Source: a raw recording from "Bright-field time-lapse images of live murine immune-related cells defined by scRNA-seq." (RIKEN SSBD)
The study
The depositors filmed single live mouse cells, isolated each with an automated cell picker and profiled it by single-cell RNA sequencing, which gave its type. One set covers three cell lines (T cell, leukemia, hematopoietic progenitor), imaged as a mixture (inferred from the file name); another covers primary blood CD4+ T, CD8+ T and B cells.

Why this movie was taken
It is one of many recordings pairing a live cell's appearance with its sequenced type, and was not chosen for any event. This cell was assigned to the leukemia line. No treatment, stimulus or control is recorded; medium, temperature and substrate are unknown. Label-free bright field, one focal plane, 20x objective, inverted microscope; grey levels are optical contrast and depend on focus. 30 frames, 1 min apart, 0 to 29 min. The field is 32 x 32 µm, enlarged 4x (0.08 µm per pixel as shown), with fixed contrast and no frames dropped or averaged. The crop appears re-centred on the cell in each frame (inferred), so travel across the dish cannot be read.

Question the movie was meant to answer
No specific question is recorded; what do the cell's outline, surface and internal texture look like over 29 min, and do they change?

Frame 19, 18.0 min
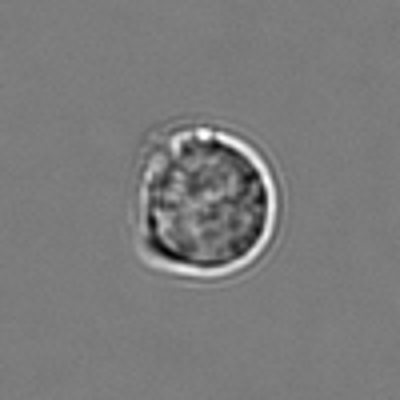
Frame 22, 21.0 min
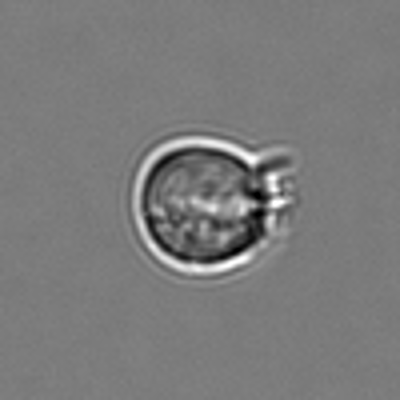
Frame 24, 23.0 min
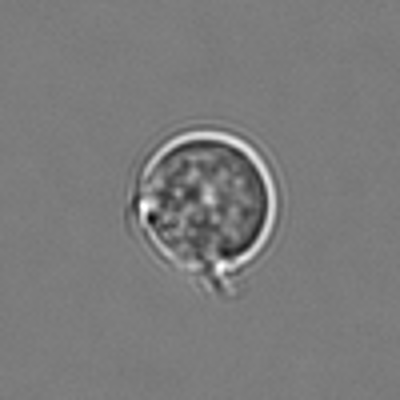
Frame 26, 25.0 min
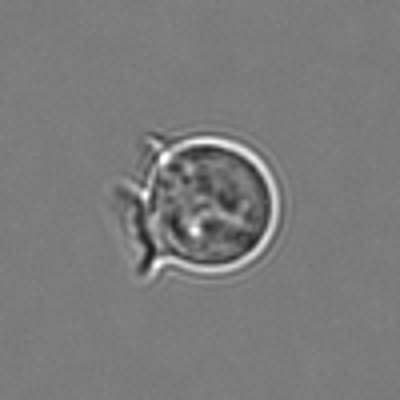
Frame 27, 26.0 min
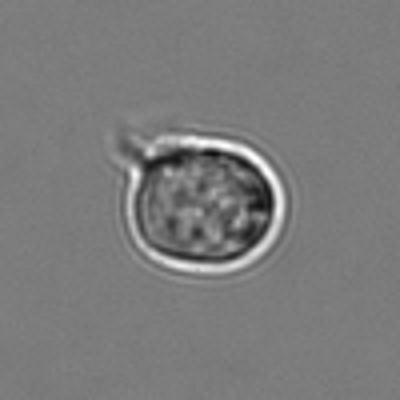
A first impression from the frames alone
The active or folded surface site travels almost a full turn around the cell in one direction. Seen: the site advances or holds at every step from 18 to 26 min (upper-left rim, top, right, lower right, bottom, left, upper left). Each step is well under half a turn, so the direction is unlikely to be an aliasing artefact unless motion is much faster than the sampling. Where the mottling could be matched (21-22, 24-25 min), it did not turn with the site. Established: protrusions circle the periphery in spreading cells and as 'circus movements' of rounded embryonic cells. Inference: a travelling cortical actin or contractility wave could run at about 40 degrees per minute in an unstimulated suspended leukemia cell. Steady rolling of one fold remains the main rival, and the window was chosen after viewing.

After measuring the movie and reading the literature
Ruffling spot seems to circle one cell once
In one of six cells, a mouse leukemia cell filmed once a minute, the main ruffled or spiky spot on the edge stepped round in one direction for about one turn in eight minutes, but three of those nine frames had more than one such spot, so a single travelling patch is not shown.

What the claim most needs cannot be tested here: whether one patch travels, whether the surface turns, and what drives it would need frames seconds apart, a surface mark and an actin reporter.

What is seen is this. A round leukemia cell about 10 um across puts out spikes, combs and ruffles. In frames 19-27 (18-26 min) the main disturbed place, scored by eye with order, rotation and mirroring hidden, steps clockwise by about 380 degrees, with one hold and no step above 83 degrees. An automated score agrees within 37 degrees. Over the whole movie the longest one-way run (p 0.004-0.02) and a direction measure that needs no choice of site (p 0.001-0.004) exceed chance. A synthetic circling site is recovered; static and random ones are not flagged.

Several results cut the other way. It happens once, in 1 of 6 cells and 1 of 4 leukemia cells. Frames 19, 24 and 26 have more than one disturbed place. Without the transitions touching those frames the combined bias falls to p=0.04, and neither half of the score is significant alone (0.16, 0.94). Material outside the rim shows no significant bias even with every frame (0.20). Only 14 of 48 alternative choices of site keep the order. Outside the window the bias is not significant (0.09). Runs with unlimited step size give shuffle p 0.15-0.17. The observation is therefore only partly confirmed.

Does the cell roll? Outside the window the internal mottling keeps its orientation from minute to minute (z 4.0 without rotation, -1.3 at -45 degrees). Inside it, where it matters, the test does not decide (z 1.3 without rotation, 0.8 at the site's own steps), and frames 26-27 lean towards turning. The first reader's remark that the mottling did not turn is weakly supported at frames 22-23 (0.320 against 0.013) but not at 25-26 (0.217 against 0.156).

New protrusions forming in turn at different places are the likeliest reading (about 45%), then rolling or a turning cortex (about 30%), then one circling patch (about 20%). Static optics are unlikely, but re-centring, one focal plane and an excerpt chosen after viewing all flatter the pattern.

The record does not mention it. Lipid domains circling rounded Dictyostelium at about 10 um/min (PMC8479871) are the nearest result I opened. What would be new is one slower episode in a leukemia cell: a lead, not a finding.

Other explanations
1. One protrusive patch really circling the rim, such as an excitable cortical wave (about 20%). For: blind and automated order agree. Against: continuity not sampled; the result leans on the multi-site frames; no actin or contractility marker; 1 of 6 cells.
2. Rolling or tumbling with one fold, or a cortex turning over a still nucleus (about 30%). For: bright rods or bands cross the cell face in frames 2-3, 18, 22; re-centring hides travel; inside the window the mottling does not decide (z 1.3 at no rotation, 0.4-0.8 at the blind site steps and about 0 at the automated steps over 30 deg). Some steps fit the site's turn better than no turn: frames 26-27 (correlation 0.179 against 0.022) and, slightly, 23-24 (0.192 against 0.165). Against: outside the window mottling keeps its orientation (z 4.0 at no rotation, -1.3 at -45 deg), and the site changes form each minute. Pairs share frames, so these z values are approximate.
3. Aliasing: faster or opposite circling sampled once a minute. Not testable; overlaps rival 1.
4. Optical or processing artefact (under 5%). The static left halo cannot advance, and the static control gives p=0.57. No frames were averaged or dropped by the record. Re-centring of the crop removes travel but not image rotation, and the single focal plane hides sites on the top or underside. The eight-minute excerpt was chosen after viewing and makes the movie look more ordered than the rest of it is.

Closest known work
Nearest, PMC8479871 (opened, passages read): PIP3 domains travel horizontally around rounded, latrunculin-treated Dictyostelium at about 10 um/min and can reverse. Same: circling of a near-spherical cell over minutes. Differs: lipid reporter, no protrusions, amoeba.
PMC3305346 (opened, passages read): non-adherent Dictyostelium show curvature waves along the outline at about 35 um/min, absent in myosin II nulls. Same: outline change travelling in cells off the surface. Differs: front to back on alternating sides, 4 s frames, almost ten times faster.
PMC5762918 (opened, a check, returned only a Methods and closing passage; abstract): stimulated immune cells (RBL-2H3) with fast cortical waves. Differs: stimulated, cortical protein markers.
PMC7380942 (not opened, abstract): RhoGTPase waves in migrating cells.
PMC4807848 (opened): no match for circling.
From memory, not found in searches: circus movements of embryonic cells; cortical oscillation in lymphoblasts lacking microtubules. Leads only.
Left as new: at most one such episode in a mouse leukemia cell, unconfirmed.

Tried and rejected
Uncorrected halo-gap score: biased by a static left-side dip. Best-run statistic with unlimited steps: signs unreliable near half a turn; the <=100 deg limit was added after seeing those results, so its p values are somewhat optimistic. Interior tracking by polar correlation: recovers an artificial -47 deg turn as -48, but real mottling decorrelates within a minute (0.39 against 0.35 for distant frames), so it is inconclusive in the window.
Withdrawn from my first draft: that frames 24-25 prefer no rotation. The site moves only 9-14 deg there in both scores, and correlation is high either way (z 2.3-2.5 against 2.7). Also corrected: the cell types of the opened movies.
Clockwise travel already from 11 to 18 min (308, 225, 160, 30, 45, 0, 320): one -130 step and two-site frames leave it ambiguous, and the bias outside the window is not significant.

